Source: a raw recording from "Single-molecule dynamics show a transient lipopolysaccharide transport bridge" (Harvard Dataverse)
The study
The authors image single dye-labelled subunits (LptA, B, C, D or E) of the machine that carries lipopolysaccharide from the inner to the outer membrane of bacteria (live Escherichia coli, inferred). Other recordings test arabinose-induced LptC variants or LpxC inhibition.

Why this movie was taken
One of many recordings collected to track each subunit; not chosen for what it shows. Cells are untreated, with no stimulus recorded. Yellow to white: LptC, the inner-membrane-anchored subunit (tag and dye unknown), in TIRF, which lights only the cell side next to the coverslip. Blue: cell bodies from one inverted phase-contrast still taken about 28 s earlier and repeated in every frame; it cannot show change and may be slightly offset. Single panel, 150 frames 0.10 s apart (0 to 15.2 s), the start of a 51 s recording. Spot-rich crop 30.7 µm wide, 0.080 µm per pixel, enlarged 2x, lightly smoothed, static background subtracted, fixed contrast with the brightest objects saturated; no bleach or drift correction. Spots are diffraction-limited and can vanish by bleaching, blinking or leaving the lit zone; some may be dye on the glass.

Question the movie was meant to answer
Where do LptC spots appear relative to the cells, and how does each behave over time in position and brightness?

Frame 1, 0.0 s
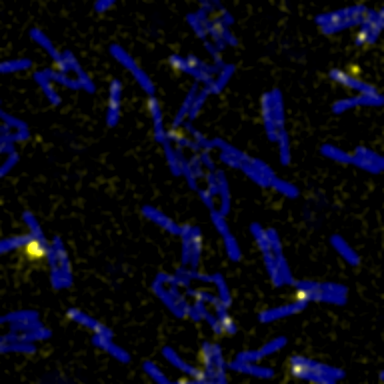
These are rod-shaped bacteria, inferred to be live E. coli, which must keep supplying lipopolysaccharide to the outer leaflet of their outer membrane. From other work, the ATPase LptB with LptF and LptG extracts lipopolysaccharide from the inner membrane. LptC, anchored there by one transmembrane helix, passes it through its periplasmic domain to LptA and on to LptD/E in the outer membrane, so the joined proteins form a bridge across the periplasm. LptC outside a bridge should diffuse in the inner membrane, whereas LptC in a bridge should be held nearly still by the slow outer-membrane partner. Tracking labelled molecules can therefore probe how often and how long LptC is held.

At the start, the untreated cells lie singly and in touching groups, and only some carry a distinct LptC spot; sparse labelling makes this no measure of LptC abundance. Some spots sit along cell bodies, including more than one in a short upright cell, and others lie near cell ends. The saturated patch beside a cell junction is too bright for one molecule compared with its neighbours and is probably an aggregate or several dyes. An isolated spot just off a cell may be dye on the glass. One frame cannot separate held from diffusing LptC.

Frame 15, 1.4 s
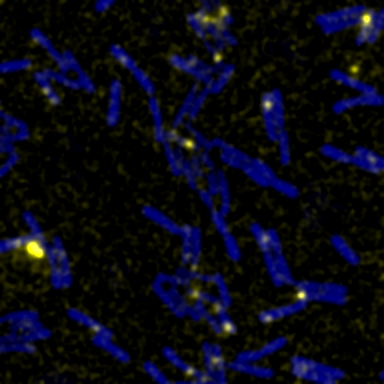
LptC molecules now separate into ones that hold position and ones that do not, as expected if some are anchored and others diffuse in the inner membrane. A spot at the junction of two cell ends stays put for the whole 1.4 s, and another in the central cell cluster stays nearly fixed from about 0.5 s. A typical freely diffusing inner-membrane protein should wander roughly a micrometre in that time, so these molecules are probably held. That fits LptC in a bridge but does not prove it, because dye stuck to glass would also stay still. The isolated off-cell spot is just as stationary, strengthening that reading for it.

Elsewhere, LptC signal changes within fractions of a second. The short upright cell loses its spots. In the packed group at the lower edge, a bright LptC spot near a cell end holds still for 0.9 s, then is replaced at 1.0 s by a fainter, smeared signal 0.3 to 0.5 µm inward. Release into faster, blurred diffusion would look like this, but so would bleaching that leaves another, mobile molecule in view, so it does not show a bridge coming apart. The saturated patch persists, consistent with many dyes.

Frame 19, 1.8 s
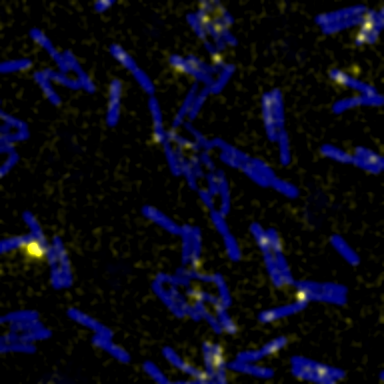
Most LptC outside the fixed spots is probably still diffusing in the inner membrane, while a few molecules stay held. The LptC spot at the junction of two cell ends keeps both its place and its brightness, now for 1.8 s. The spot in the central cluster, which had been nearly fixed, dims in place from about 1.6 s and is faint by 1.8 s. It leaves no moving spot nearby, so bleaching or blinking is more likely than release into the membrane. If the dimming over several frames is real, it hints at more than one dye, since a single dye should go dark in one step.

At the left edge of that cluster, another LptC spot appears at 1.6 s and stays for three frames, too briefly to call it captured. In the upper-right cell group, signal shifts, nearly vanishes at 1.7 s and returns at 1.8 s. Blinking or different molecules crossing the lit zone could both explain this, so a one-frame loss cannot be read as a bridge dissociating.

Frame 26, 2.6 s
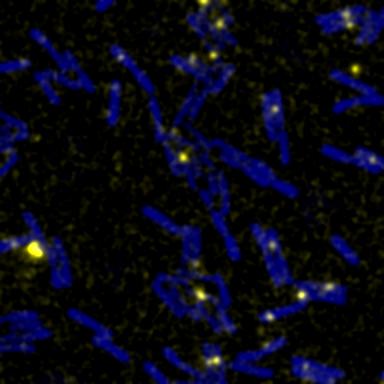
LptC keeps showing both behaviours. The molecule or molecules at the junction of two cell ends stay put and bright for a full 2.6 s. In the ring-shaped group below centre, another LptC spot has held within about one spot width since 1.9 s and brightened, making it a new candidate for a held molecule. A dimmer LptC in a cell pair at the edge of the field has kept its place since 0.1 s, about 2.5 s, so brightness is no guide to which molecules are held. The paired cells above the junction behave differently. Two LptC spots at 1.9 s give way to a faint one near the other end, then almost nothing, and a spot returns by 2.6 s, as expected for diffusing molecules crossing the lit zone.

In the central cluster, the faded spot recovers in place at 2.1 to 2.2 s, which favours dye blinking over release for its earlier loss. It goes dark again as another spot appears about 1 µm away at 2.3 s and stays. That is a large step for one membrane protein in 0.1 s, so it is probably a different molecule. The isolated off-cell spot brightens in place, so slow intensity changes alone are weak evidence for several dyes, softening my earlier suggestion.

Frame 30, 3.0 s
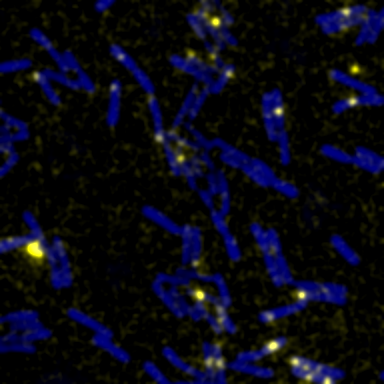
LptC molecules still hold or roam side by side. The junction spot has kept its place for 3.0 s and the spot in the ring-shaped group for 1.1 s, both well beyond what free membrane diffusion should allow. In the horizontal cell pair touching the junction, the LptC spot near the far end fades at 2.8 s to a faint signal about 0.3 µm inward, probably by diffusing away or going dark.

In a V-shaped cell pair below, an LptC spot brightens as it drifts about half a micrometre along the cell, then barely moves over the last three frames. A diffusing molecule slowing down would look like this, because a slower molecule blurs less within each exposure. Three frames are too few to call it bridge capture.

The packed group at the lower edge goes from one weak spot to several within 0.4 s, too fast for new synthesis. Existing molecules probably entered the lit zone or their dyes switched on. The central-cluster spot dims roughly in place, which does not show release.

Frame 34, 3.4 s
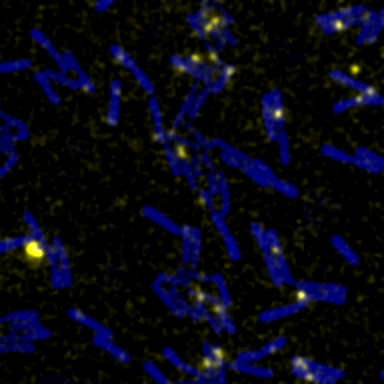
A few LptC molecules stay held while the rest keep exchanging places in the inner membrane. The junction spot now spans 3.4 s without moving. The ring-group spot keeps its place to 3.3 s, then drops to about half its brightness in one step at 3.4 s. The remaining LptC does not move, so the simplest reading is two emitters there, one of which bleached, blinked or left.

In the V-shaped cell pair near the lower edge, the slowed LptC stays bright to 3.1 s, smears along the cell at 3.2 s and is faint by 3.4 s. Renewed diffusion could do this, as could bleaching over other moving molecules, so the pause looks transient rather than proven bridge capture.

In the paired cells above the junction, an LptC spot sharpens at 3.1 s and holds for four frames, a new but short-lived candidate. Central-cluster signal brightens, then shifts nearly half a micrometre by 3.4 s, so it is not firmly held. In the upper-left group, a new spot appears while another is still visible at the far end, so these are probably different molecules, not one that jumped.

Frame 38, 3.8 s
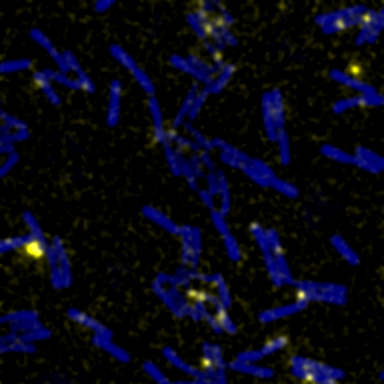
LptC keeps its split behaviour, and how held spots end is now clearer. In the upright pair near the off-cell spot, LptC that has stayed bright within about 0.3 µm since 2.8 s dims in place at 3.7 s and is almost gone by 3.8 s. Bleaching or blinking explains this best, though release followed by fast, blurred diffusion could look similar. The visible hold of about 0.9 s is therefore only a minimum for any binding. In the paired cells above the junction, the candidate that sharpened at 3.1 s is weaker but still in place at 3.8 s.

In the ring-shaped group, the LptC left after the drop at 3.4 s stays at exactly the same site to 3.8 s, now 1.9 s after it appeared, while a second spot beside it, about 0.7 µm away, is clear by 3.7 s. Two emitters are therefore present, and the first remains a strong held candidate. Another LptC in the upright cells at the lower edge has kept its place for about 1.1 s.

The central-cluster LptC, already shifting at 3.4 s, is lost within one frame, as expected for a mobile molecule or a dye switching off. At a cell end near the lower edge, LptC appears at 3.6 s and lingers but smears along the cell, so it is probably not firmly held. The junction spot remains fixed at 3.8 s.

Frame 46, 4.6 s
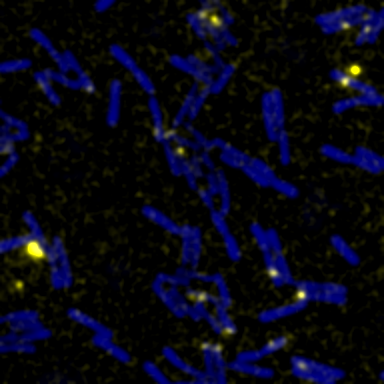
LptC molecules keep both behaviours, and this interval offers a useful internal control. The isolated off-cell spot drops to about a third of its brightness for a single frame at 4.3 s, then is back at the same place, as bright as before, by 4.4 s. Something that never moved can therefore dim and recover, probably by dye blinking, so a brief loss inside a cell says little about a bridge coming apart.

On the cell beside it, LptC appears within one frame at 4.4 s and barely shifts by 4.6 s; another brightens at 4.4 s near the lower end of the paired cells above the junction. Arrival from the unlit membrane or dye switching on would explain both, too briefly to call capture.

In the ring-shaped group, the LptC in place since 1.9 s does not move. At that group's lower tip, signal passes from one site to another about 1.2 µm away at the cell end by 4.6 s. Both sites are lit together at 4.4 s, so exchange between two molecules explains this better than one molecule diffusing. In the central cluster, a spot flickers from 4.1 s without clear displacement, a new held candidate. In the upright cells at the lower edge, the LptC held since 2.7 s is lost at about 4.5 s, after some 1.8 s. The junction spot stays fixed.

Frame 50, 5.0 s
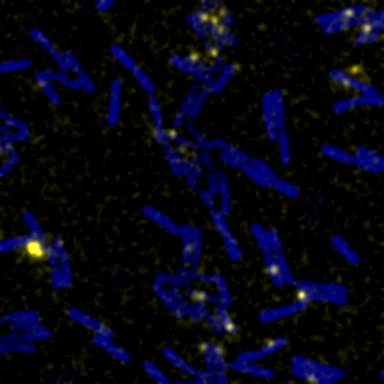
LptC continues to split between held and roaming, and one recent arrival is now a better held candidate. In the paired cells above the junction, the LptC that appeared at 4.4 s stays within about 0.3 µm to 5.0 s, tighter than free membrane diffusion should allow. The ring-group LptC present since 1.9 s also keeps its place, now for 3.1 s, second only to the junction spot inside cells. LptC on the cell beside the off-cell spot lacks that persistence, dimming from 4.8 s while faint signal spreads along the cell, so release, bleaching and exchange between molecules all remain possible.

The off-cell spot itself dims sharply in place at 5.0 s, again showing intensity loss without movement. The central-cluster candidate does likewise, favouring dye behaviour over release.

Near the upper cell cluster, two LptC spots become clear at 4.8 s and shift only slightly through 5.0 s, too short to call binding. In the upper-right group, a spot is displaced by nearly 1 µm in the last frame, so replacement by another molecule is at least as likely as movement. The junction spot stays fixed.

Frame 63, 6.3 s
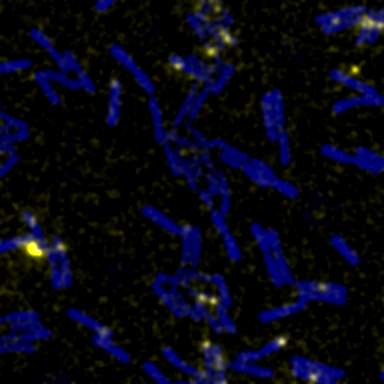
The longest LptC hold in view ends. The junction spot kept its place to within 0.03 µm to 5.7 s, then at 5.8 to 5.9 s it dims while shifting about 0.2 µm, and it is gone by 6.0 s. A single dye bleaching should go dark in one step without moving, so this looks more like several emitters going out one after another, or a molecule that loosened before it was lost. Signal in the adjoining horizontal pair lies about 2 µm away and is already faintly visible at 5.9 s, so it is probably another molecule. The hold remains a minimum.

In the paired cells above, the LptC held since 4.4 s dims in place at 5.9 s and is almost gone at 6.0 s, after about 1.5 s. A focus change is unlikely because spots elsewhere stay sharp.

Other LptC stays held. In the ring-shaped group, the molecule present since 1.9 s keeps its place throughout, now 4.4 s, and is joined by a second about 1 µm away from 5.9 s; their coexistence shows at least two emitters. Another stays near a lower cell end from 5.4 s. Beside the saturated patch, LptC signal shifts and smears along the short cell, as diffusion would predict.

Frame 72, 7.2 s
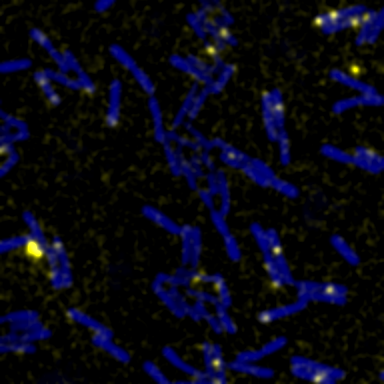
LptC keeps exchanging between held and roaming spots. In the ring-shaped group, the newer candidate drops out at 6.6 s. The older one goes dark for a single frame at 6.7 s, returns at the same site and brightness at 6.8 s, and is lost at 7.0 s. That gap is best explained by a blink, so one LptC was probably held there for about 5 s, with bleaching the simplest end.

At the upper end of a cell near the lower edge, LptC stays near one place to 7.1 s and is gone by 7.2 s, while a second spot about 1.8 µm away persists from 6.7 s. That argues against focus loss and suggests one dye switched off or one molecule left. In the packed group beside it, another LptC has become fixed from 6.7 s.

In the short upright cell, signal moves to the other half of the cell by 6.5 s, but at 6.6 s both places are faintly lit together, about 2.6 µm apart. They are therefore different molecules; the later one lingers near its pole. In the paired cells above the former junction spot, LptC appears mid-cell, then near the lower end and holds there about 0.5 s, a new but brief candidate.

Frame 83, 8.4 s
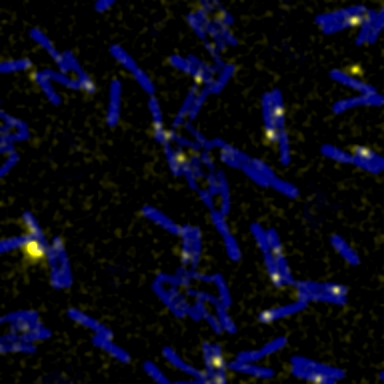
LptC still splits into held and roaming molecules, and the best held candidates now span this whole interval. In the upright cells at the lower edge, one LptC spot keeps its place throughout, about 1.7 s since 6.7 s, and in the packed group beside them another has stayed fixed for the same time, with scatter of only about 0.06 µm. In the horizontal pair at the former junction, LptC settles near the far end and brightens from about 8.3 s. All fit LptC caught in a bridge, although stuck dye would look the same. In the upright pair near the off-cell spot, LptC stays within about half a micrometre from 7.4 s. A second spot is visible about 2 µm away by 8.4 s, so these are separate emitters. The central cluster gains a candidate that persists from about 7.7 s.

Spots that linger at cell ends are weaker evidence, because the curved pole can hide movement. One is in the cell below the former junction, and a dimmer one has sat at a pole in the upper-left group since 7.2 s. In the upper-right group, signal dims at 7.7 s, recovers by 7.8 s and rearranges, as expected from mobile molecules or blinking. The short upright cell loses its polar spot by 7.4 s, leaving no sign of whether LptC moved away or its dye went dark.

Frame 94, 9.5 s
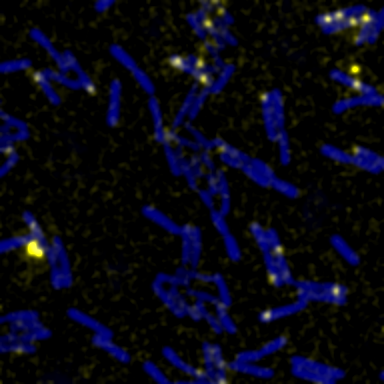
LptC keeps turning over at most sites while some holds lengthen. In the packed group at the lower edge, the LptC fixed since 6.7 s is last seen in place at 9.3 s, a hold of about 2.6 s. In the horizontal pair at the former junction, the spot near the far end has stayed put since about 8.3 s, within 0.04 µm, though stuck dye would look alike. In the cell below, the LptC at the tip slides about half a micrometre toward the end of the pole at 8.8 to 9.0 s, nearly vanishes there, and comes back along the cell by 9.5 s. Movement around the curved, poorly lit pole fits this better than blinking in place, so it is confined rather than firmly held.

In the upright pair near the off-cell spot, a third LptC appears at the upper pole by 8.8 s while the earlier two are still visible, so it is a separate emitter. The mid-cell LptC then disappears by 9.0 s; the lower one shifts slightly and is gone by 9.3 s.

The upper-right group goes from one clear spot to four in a row, through smeared stages that suggest mobile LptC. New arrivals or dyes switching on explain this better than synthesis. The central-cluster candidate is lost by 8.8 s and the lower-edge upright cell's by 9.5 s, without an identifiable escape path.

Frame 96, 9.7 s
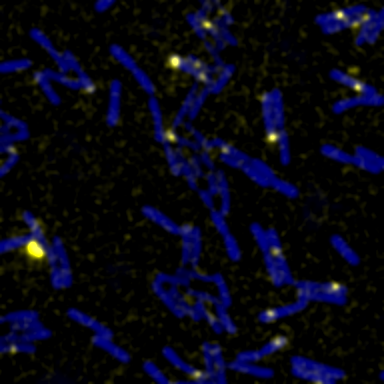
LptC keeps both behaviours, and the upright paired cells near the off-cell spot show how easily exchange can pass for movement. LptC at their upper pole stays in place to 9.6 s and fades by 9.7 s, while a spot about 3 µm away at the lower end appears faintly at 9.6 s and then brightens. Both are visible together at 9.6 s, and the distance is too great for membrane diffusion in 0.1 s, so these are separate emitters, not one molecule crossing the cell.

In the horizontal pair at the former junction, the LptC held since 8.3 s shifts about 0.3 µm at 9.7 s. Its earlier scatter was only about 0.04 µm, so localization error is an unlikely cause. If it is the same molecule, this weakens both firm bridge capture and stuck dye, though replacement remains possible.

The upper-right group falls from four spots to one clear and a few weak ones, so those gains were transient. The off-cell spot again dims in place, so simultaneous losses inside cells need not mean release.

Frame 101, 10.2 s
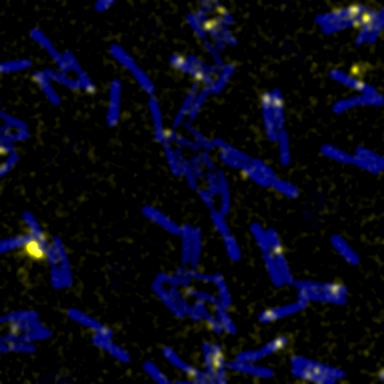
LptC keeps swapping between held and roaming states, and site by site most gains and losses look like exchange of emitters. In the upright paired cells near the off-cell spot, LptC at the lower end is lost by 9.9 s. From 10.0 s two spots sit side by side near the upper end, about 1 µm apart. The later one lies well over 2 µm from the lost spot, so it is probably a different molecule, perhaps one in each neighbouring cell.

In the upper-centre group, LptC at the cell tip dims and lies slightly inward by 10.2 s, while another about 2 µm away holds from 9.8 s. At the end of a V-shaped cell near the lower edge, a bright LptC that arrived at 9.7 s keeps its place, the clearest new held candidate. The upright cells beside it regain LptC from 9.9 s, drawn out lengthwise and split into two peaks about 0.7 µm apart by 10.2 s, so this may be two molecules rather than one moving.

In the horizontal pair at the former junction, the LptC held until 9.7 s nearly vanishes at 9.8 s and returns close by, so its hold is no longer demonstrably continuous. The off-cell spot also recovers unevenly in place, again favouring dye blinking for such gaps.

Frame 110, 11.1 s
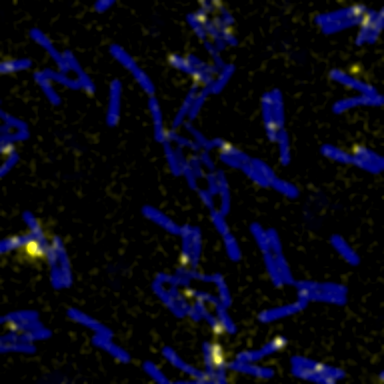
LptC still splits into held and roaming molecules. The clearest held candidate is at the end of the V-shaped cell near the lower edge, bright and fixed to within about 0.05 µm since 9.7 s, now 1.4 s. The ring-shaped group holds another: its LptC stays within about 0.4 µm from 10.3 to 11.1 s while dimming and recovering, so blinking fits better than repeated bridge breakage. At that group's lower tip, LptC signal splits, smears and regathers within about 1 µm, as mobile or exchanging molecules would. In the pair just above, LptC appears by 10.8 s and brightens in place, too briefly to call capture.

In the paired cells above the former junction spot, LptC stays fixed to 10.6 s, fades by 10.8 s, recovers at the same site at 10.9 s and is gone by 11.0 s without a trail, favouring dye blinking and loss over release. In the upright pair near the off-cell spot, upper and lower spots coexist at 11.0 s before mainly the lower remains: separate emitters again.

The saturated patch loses one lobe after 10.6 s while its core stays bright, supporting several dyes there.

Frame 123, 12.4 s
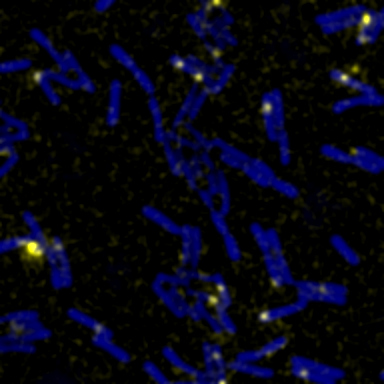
Held LptC is again replaced by fresh spots, mostly through exchange of emitters. In the ring-shaped group, the candidate present since 10.3 s keeps its place to 11.5 s and is gone by 11.8 s, a minimum visible hold of about 1.2 s with no clear escape path. LptC then appears about 1 µm from its earlier tip position, stays through 12.0 s and fades. By 12.4 s, two spots coexist on the opposite side from the lost candidate, so at least two separate emitters are there.

At the end of the V-shaped cell near the lower edge, the LptC fixed since 9.7 s ends its hold after about 1.7 s: it smears at 11.5 s, sharpens again by 12.0 s and is gone by 12.2 s. Smearing before loss suggests that it became mobile near the curved pole rather than simply bleaching, although a second molecule passing through could look the same.

In the upright pair near the off-cell spot, the lower LptC disappears by 11.3 s; another at the upper end is visible from 11.8 s and holds to 12.4 s, a new candidate. A further LptC settles in the packed lower-edge group from 12.3 s. The off-cell spot still flickers in place, so intensity loss alone cannot report release.

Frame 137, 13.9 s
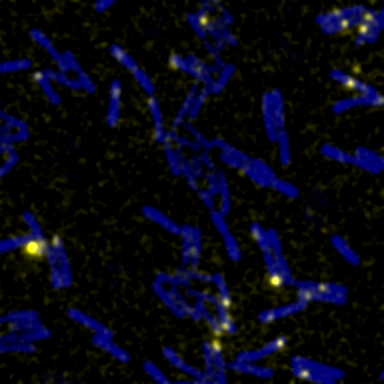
LptC at the tip of the cell below the former junction now behaves as if only loosely confined. It stays bright at the pole to 13.0 s, lies about 0.3 to 0.5 µm inward by 13.4 s, then dims. If this is one molecule, such slow, limited movement argues against stuck dye and weakens firm bridge capture, though replacement remains possible. At the former junction itself, LptC reappears at 13.4 s about 0.4 µm from the lost spot and stays, so a new molecule has settled near that site.

In the slanted pair just above, LptC lingers at the lower end, smears at 13.2 s, nearly fades, then is several times brighter by 13.9 s. A second labelled molecule arriving or a dye switching on would explain this; the gain in signal does not itself report binding.

Better held candidates lie near the lower edge. LptC in the packed group keeps its place from 12.3 s, about 1.6 s, with scatter near 0.06 µm, and LptC near a pole of the V-shaped pair stays within about 0.3 µm from 13.0 s and brightens.

Elsewhere exchange dominates. The upright pair's upper candidate fades from 12.6 s and is gone by 13.2 s, the ring-shaped group loses and regains spots, and the upper-right group again shows about four spots, too fast for synthesis.

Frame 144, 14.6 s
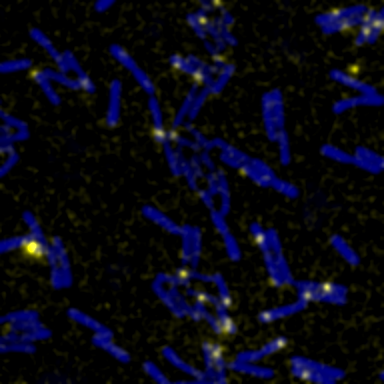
LptC in two places near the lower edge now has the best holds in view: one in the packed group has kept its place since 12.3 s, about 2.3 s, and one near a pole of the V-shaped pair since 13.0 s, dimming slightly at the end. A bridge would restrain them this way, although stuck dye would look the same. LptC at the tip of the cell below the former junction is back at its pole and barely moves, so its earlier inward shift looks like loose confinement or exchange rather than escape. The LptC near the old junction site has also stayed, within about 0.4 µm, since 13.4 s. In the horizontal pair beside it, another creeps from 14.3 s toward the cell end.

In the slanted pair, the bright lower spot drops partly at 14.1 s and is fainter by 14.3 s without a trail. Loss in stages fits more than one emitter. The upper spot vanishes as another appears about 1.6 µm away, apparently in the neighbouring cell, then returns near its old site, so these are probably different molecules.

The ring-shaped group gains two LptC spots that stay put from about 14.3 s beside one farther along, giving at least three coexisting emitters. Signal at its lower tip brightens, splits and merges, as mobile or blinking molecules would.

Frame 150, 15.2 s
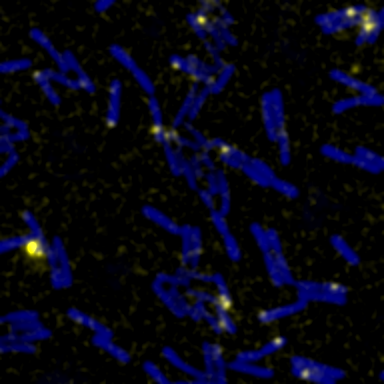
LptC in the horizontal pair at the former junction now gives one of the clearest signs of slow movement. The spot away from the junction creeps about 0.6 µm toward the cell end between 14.6 and 15.2 s in successive small steps, making about 1.1 µm since 14.3 s, then dims. If it is one molecule, this argues against stuck dye and firm anchoring there; slow or confined membrane diffusion fits better. Its neighbour at the junction, in place since 13.4 s, stays bright to 14.8 s and is nearly gone by 14.9 s, with no visible trail.

LptC near the lower edge provides the contrast: one molecule in the packed group keeps its place to 15.2 s, now about 2.9 s, and one in the V-shaped pair does so for about 2.2 s. Both are consistent with a bridge but not proof of one, and both outlast the end of this view.

In the ring-shaped group, two spots fade in place by about 15.0 s while another brightens, again favouring separate emitters. The off-cell spot flares, then dims without moving. Over 15 s, LptC shows both persistent and mobile behaviour, but disappearance alone never establishes bridge release.

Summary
LptC sits in the inner membrane and passes lipopolysaccharide toward LptA and the outer-membrane partner LptD/E. Other work predicts that LptC diffuses when free (a one-helix test protein in E. coli moves at about 0.4 µm²/s [PMC4276291]) and is held when part of a bridge, as other inner-membrane proteins are once linked to outer-membrane proteins [PMC5852019]. Over 15.2 s in untreated cells, sparse labelled LptC showed both kinds of behaviour. The junction spot stayed fixed from 0.0 to 5.7 s, then dimmed over 0.2 to 0.3 s while shifting about 0.2 µm, and was gone by 6.0 s. The ring-shaped group held one LptC almost as long (1.9 to 6.9 s, with a one-frame gap). Shorter holds included the packed lower-edge group (6.7 to 9.3 s, and 12.3 to 15.2 s, still visible at the end), the upright cells beside it (6.7 to 8.9 s), the V-shaped pair (9.7 to 11.4 s, and 13.0 to 15.2 s, still visible) and the paired cells above the junction (4.4 to about 5.9 s). Elsewhere LptC signal smeared, shifted or was replaced within fractions of a second, as expected for diffusion, exchange through the lit zone and dye blinking. LptC in the horizontal pair at the former junction crept about 1.1 µm between 14.3 and 15.2 s. There was no sustained cell-wide change, as expected without a stimulus.

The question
The movie answers this partly. LptC spots lie along cell bodies, at poles and at cell contacts, without one exclusive site (0.0, 7.2, 10.2, 15.2 s). Some keep their place for about 1 to 6 s, shown best by the junction spot at 0.0 and 3.4 s; most move or are replaced within a few frames. Only about 13% of LptC sightings on cells stayed within 0.24 µm for most of the next second, and 15% in a second LptC recording, against about 58% in one LptE and one LptA recording. So most LptC seen here is not held, although differences in labelling, spot density and dye could contribute. Brightness often fluctuates or falls without movement. The off-cell spot, probably dye on glass, does so too (4.3 to 4.4 s, 15.2 s), so loss of signal cannot be read as bridge release. Crowded cells, the earlier cell still and blinking prevent reliable bound fractions or lifetimes.

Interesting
LptC signal recurs at some poles, including the lower pole of the short upright cell (3.4, 7.2, 15.2 s), the far end of the cell below the junction (7.2, 10.2, 15.2 s) and one pole in the upper-left group, where a dim spot stays with few gaps from 7.2 to 11.7 s. This could mean polar retention, but the curved membrane may simply hide movement: one spot slid around its pole and back (8.8 to 9.5 s). My confidence is low to moderate. Comparing tracks with a freely diffusing membrane protein and simulated cells would test it.

LptC sometimes moves slowly within a small region, as in the horizontal pair (14.3 to 15.2 s). It could belong to a larger inner-membrane complex without a firm bridge, or to a slowly moving one. Confidence is low, since different molecules could mimic it. Two-colour tracking with LptB and LptA would help.

Cells differ: the isolated rod right of centre shows no spot above background in any of the 150 frames, while the upper-right group repeatedly regains several. Labelling, cell crowding or LptC amount could explain this; confidence in a biological cause is low. Denser labelling with per-cell total LptC would separate these.

